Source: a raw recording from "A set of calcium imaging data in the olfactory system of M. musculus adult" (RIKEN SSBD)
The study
Two-photon GCaMP imaging in adult mice of sensory neurons, their axon terminals in olfactory bulb glomeruli, and mitral/tufted (M/T) cells, comparing activity during nasal airflow (natural breathing, artificial sniffing or continuous flow) and during odors at several dilutions.

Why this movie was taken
It is one of a series of short scans of the dorsal bulb recording ongoing activity in an anesthetized mouse, with no odor listed. GCaMP3 (brighter when calcium rises) reports M/T cell dendrites in glomeruli; the mouse line is not stated. Both panels show the same 509 x 509 µm field, 1.99 µm per pixel. Left: fluorescence in gray, fixed contrast, lightly smoothed. Right: dF/F against the mean of the whole movie, 5 µm blur: black no change, red +12%, yellow +32%, white +60% or more, blue -10%, cyan -20%. There are only 3 frames, 0.429 s apart (0.0 to 0.9 s), so each frame is part of its own baseline. There is no motion or bleaching correction. Sniff times are unknown and the scan is too slow to resolve sniffs; fast flicker or banding may be aliasing.

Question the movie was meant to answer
Without a listed odor, does the M/T dendrite signal change from frame to frame, and if so, where in the field?

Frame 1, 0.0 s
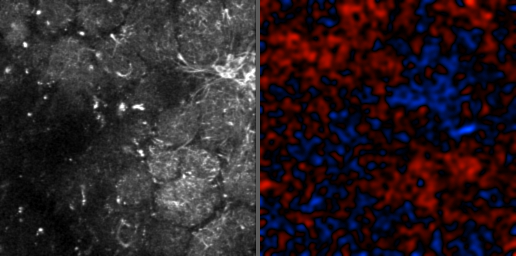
The mitral and tufted (M/T) cells, the output neurons of the olfactory bulb, send apical dendrites into glomeruli, where they branch into tufts. There, olfactory sensory axons expressing the same receptor release glutamate onto them, while local interneurons shape the response. Depolarization and spiking let calcium into the dendrites; GCaMP3 follows with a short lag and fades over a few hundred milliseconds (about 0.2 s in heart cells, PMC4630588). Even without odor, breathing moves air over the sensory neurons and excites them partly by mechanosensation, and M/T cells lock to that rhythm, 2-4 Hz in anesthetized rodents (PMC7378796). This scan therefore asks whether resting dendritic calcium fluctuates, and whether it does so glomerulus by glomerulus.

The glomeruli appear as rounded balls of fine dendrites, roughly 50-120 µm across, separated by dimmer gaps and best filled in the lower right cluster. Thicker processes converge beside the upper right glomeruli, probably dendrite bundles. The dim left side may hold little labeled dendrite in this plane.

Calcium signal is now about 2-4% above the movie mean in the lower right cluster, most of the upper left glomeruli and the top of the upper right one. It is about 2-3% below the mean in the dim gap beside the fan of processes. A thin process just inside the glomerulus below the fan stands out as much weaker, nearly 12% below its own mean, perhaps one dendrite at rest. These patches span several glomeruli and partly run in bands along the scan rows, so a rhythm shared by many glomeruli may be caught at different moments. Averaged over a glomerulus they exceed noise, but a three-frame baseline makes each value relative.

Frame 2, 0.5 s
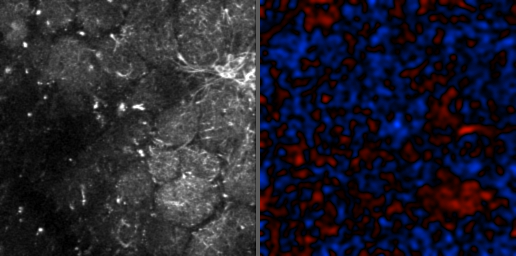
The M/T dendrites of neighboring glomeruli now part ways, as expected if each glomerulus follows its own sensory input and local inhibition. The largest glomerulus of the lower right cluster stays about 2% above the movie mean, most clearly in its right half, though the patch spills past its edge. The two smaller glomeruli above it fall by 5-6 percentage points to slightly below the mean. This weakens the earlier remark that the patches simply span several glomeruli.

The dendrites of most upper left glomeruli drop from slightly above to slightly below the mean, while one near the top edge rises, and a glomerulus below the fan of processes recovers. Because the rows are scanned in sequence, such broad changes could reflect sniff phase. Faster scans from the same series show M/T dendrites fluctuating at about 2.7-2.9 Hz, a breathing-like rate that frames 0.43 s apart would alias.

The clearest single event is in one thin process just inside the glomerulus below the fan, about 35 µm long. Barely visible before, it now brightens by roughly a third, while bright processes a few micrometers away keep their places and nearly their brightness. Sideways movement is not detectable, and a focus shift should have changed the neighbors too, so one dendrite or branch probably gained calcium. The glomerular changes are small, so spontaneous activity there is probable, not proven.

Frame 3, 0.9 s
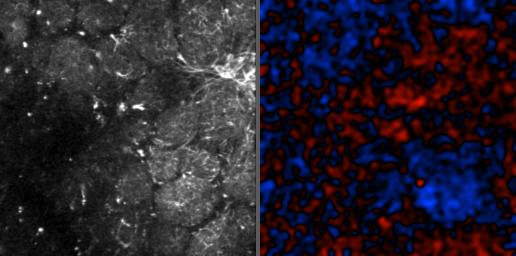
The largest glomerulus of the lower right cluster now loses dendritic calcium while M/T dendrites elsewhere gain it, the clearest sign so far of locally organized ongoing activity. It falls by about 7 percentage points, from about 2% above the movie mean to about 5% below, and its lower left limit follows the glomerular edge. Its two smaller neighbors, which made most of their drop a step earlier, slip only slightly further, so the cluster falls in a staggered way. Probably excitation eased or local inhibition grew in each glomerulus at its own time. Since frames this far apart undersample breathing, different moments of one rhythm would also fit, and the true rate of decay is unknown.

Meanwhile, dendrites in a dim, rounded area beside the fan of processes rise to about 4-5% above the mean. The lower part of the upper right glomerulus rises slightly while its top edge falls, and the upper left glomeruli stay or become slightly low. Glomeruli on the same scan rows differ, so row timing of one uniform rhythm cannot explain the whole pattern, although glomeruli with different sniff phases could.

The thin process below the fan keeps more than half of the brightness it gained, which suits a calcium rise now decaying. A separate spot where the largest glomerulus meets its smaller left neighbor brightens by nearly half, opposite to the dendrites around it. The bright process beside it does not, so this too is probably local, perhaps another dendrite or a small juxtaglomerular cell. Three frames cannot show a rhythm or tie these changes to sniffing.

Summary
Mitral and tufted (M/T) cells carry the olfactory bulb's output. Within each glomerulus, their dendritic tufts receive glutamate from sensory axons sharing one receptor, under control of local interneurons, and GCaMP3 reports the resulting dendritic calcium with a lag. Even without odor, breathing moves air over the sensory neurons and M/T cells lock to that rhythm (PMC7378796).

Over 0.9 s, the glomeruli kept their structure and position while their calcium signal shifted by a few percent. At 0.0 s, dendrites in the lower right cluster and most upper left glomeruli were about 2-4% above the movie mean, and those in the dim gap beside the fan of processes were below it. At 0.5 s, the largest lower right glomerulus stayed high while its smaller neighbors and most upper left glomeruli fell back, and one thin process below the fan brightened by roughly a third. At 0.9 s, the largest glomerulus fell to about 5% below the mean, while dendrites in the dim area beside the fan rose to about 4-5% above it. Eased excitation or stronger local inhibition probably explains the fall, but neither was measured.

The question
The movie answers this largely. The M/T dendrite signal does change without a listed odor, and the change is regional. The best glomerular evidence is the largest lower right glomerulus, about 2% above the mean at 0.0 and 0.5 s and about 5% below it at 0.9 s, with part of its edge limiting the patch. The dim area beside the fan does the reverse, below the mean at 0.0 and 0.5 s and above it at 0.9 s. Most upper left glomeruli drop after 0.0 s and stay low. The sharpest evidence is local: one process brightens at 0.5 s and stays partly bright at 0.9 s between nearly steady neighbors. These changes exceed noise and no sideways movement is detectable, so neural origin is likely, but focus drift is not fully excluded and each frame helps set its own baseline. Part of the pattern runs in bands along the scan rows. Faster scans of the same series show a 2.7-2.9 Hz fluctuation of several percent, with some regions out of step, so an aliased breathing rhythm is a leading explanation. Sniff coupling itself remains unanswered here.

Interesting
1. The largest lower right glomerulus and the dim area beside the fan move in opposite directions between 0.0 and 0.9 s, and the smaller glomeruli of the cluster drop one step before the largest. Different sniff phases, different airflow sensitivity or inhibition between glomeruli could cause this, though strong lateral inhibition was scarce in one study (PMC6367436). Slight tissue tilt could contribute. Confidence is moderate that the differences are real, low for the cause. Longer, faster scans with recorded breathing, a calcium-independent marker and naris closure would test it.

2. Two small structures change on their own. The thin process below the fan brightens by 0.5 s and fades partly. A spot between the largest glomerulus and its smaller left neighbor is low at 0.0 and 0.5 s and nearly half brighter at 0.9 s, as the surrounding dendrites dim. Single dendritic branches or, for the spot, a juxtaglomerular cell would fit; a very local focus change is less likely because adjacent bright structures do not follow. Confidence is moderate for local calcium rises, low for cell identity. High-zoom imaging with an interneuron marker would help.

3. Scattered bright spots outside the glomeruli keep their places, and most stay within about 5-10% of their mean. They could be dendrites crossing the plane, small cell bodies or autofluorescent deposits. Their stability argues against sideways movement, but less strongly against focus drift. Confidence in their identity is low. A z-stack and a second emission channel would separate these options.

